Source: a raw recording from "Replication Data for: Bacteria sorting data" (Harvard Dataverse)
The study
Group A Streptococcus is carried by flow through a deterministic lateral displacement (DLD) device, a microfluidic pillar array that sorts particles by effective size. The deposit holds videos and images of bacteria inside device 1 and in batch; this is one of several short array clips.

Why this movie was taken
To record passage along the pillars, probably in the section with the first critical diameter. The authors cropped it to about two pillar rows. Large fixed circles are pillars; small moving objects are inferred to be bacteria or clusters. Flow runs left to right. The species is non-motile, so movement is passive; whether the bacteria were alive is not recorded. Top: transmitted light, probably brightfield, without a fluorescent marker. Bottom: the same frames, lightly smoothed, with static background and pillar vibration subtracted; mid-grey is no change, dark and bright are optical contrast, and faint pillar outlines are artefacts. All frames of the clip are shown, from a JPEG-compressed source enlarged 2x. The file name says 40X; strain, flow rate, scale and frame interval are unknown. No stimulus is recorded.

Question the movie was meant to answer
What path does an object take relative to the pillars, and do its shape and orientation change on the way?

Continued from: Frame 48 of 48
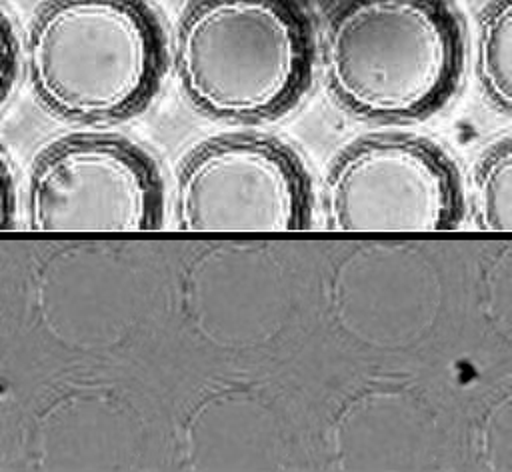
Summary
Group A Streptococcus has no flagella, so its cells move through the pillar array only as the fluid carries them. Daughter cocci can stay joined after division, making the clump or chain, rather than the single cell, the unit the array sorts. The frame interval is unknown, so times are frame numbers. No body could be made out in the lane at frame 1. A compact body, probably several joined cocci, showed at the edge at frame 3 and was inside by frame 5. It crossed the narrowest parts of three gaps at about frames 12–15, 26–29 and 40–43. It rose slightly over each lower pillar, sank slightly afterwards, and moved more than twice as fast in the throats as in the open spaces, as passive cells would in converging and diverging flow. It never visibly stuck, broke or dropped between the lower pillars. Its outline changed from a tapered body to a two-lobed one, then a triangle (frame 36) and finally an arrowhead (frames 45–48). Several very faint bodies also drifted along the lane during most of the clip, closer to the lower row and at about half to four-fifths of the clump's speed over the same stretch. A second dark particle was entering at frame 48.

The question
The movie answers partly. The path is clear for one object: it stayed in one lane past three lower pillars, near mid-gap in each throat (frames 12–15, 26–29, 40–43) and slightly toward the lower row between them (frames 20, 34, 48). Its height beside the row repeated to within about one hundredth of the pillar spacing. This is compatible with bump mode, and the depositors label the clip "displaced", but a zigzagging particle can also pass several pillars before crossing [PMC8951003], and the row's tilt to the flow is unknown. Orientation probably changed: the notch faced downstream at frames 20–22 and 31, but upstream at frames 45–48. The projected shape changed too, but rolling, focus and pillar halos could explain that without true deformation. No lasting stretch or fragmentation was seen.

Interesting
1. The clump stayed whole through three constrictions. Shared septal walls or surface adhesion may resist this shear, which would keep its effective size stable. In streptococci generally, wall hydrolases separate the daughters [PMC5393624]. I am fairly confident that no large piece separated, but single lost cocci could be missed. Higher flow rates, with and without a cell-wall hydrolase or protease, would test the joint's strength and type.

2. The clump turned slowly and unevenly: its notch faded near the second and third gaps (frames 24, 36) and ended up reversed. Shear near pillars may roll a compact clump in steps, changing the width it presents. In a sister clip, a larger, longer clump rocked toward the flow direction in each gap and swung back afterwards, so compact clumps may turn more freely than long ones. Confidence is low to moderate. Fast, high-magnification imaging of wall-labelled cells would separate rolling from folding.

3. The fixed speck stayed put as the clump passed over it (frames 36–40). It could be an adhered coccus, possibly a seed for fouling, or simply debris. Confidence that it is fixed is high; that it is bacterial, low. Focus stacks, DNA staining and long recordings would test this.

4. The faint bodies took lower, slower paths than the clump. They may be small cells or debris on streamlines near the lower pillars, or near the floor or ceiling. Confidence that they move is high; their identity and depth are unknown. Stained cells and focus stacks would test this.

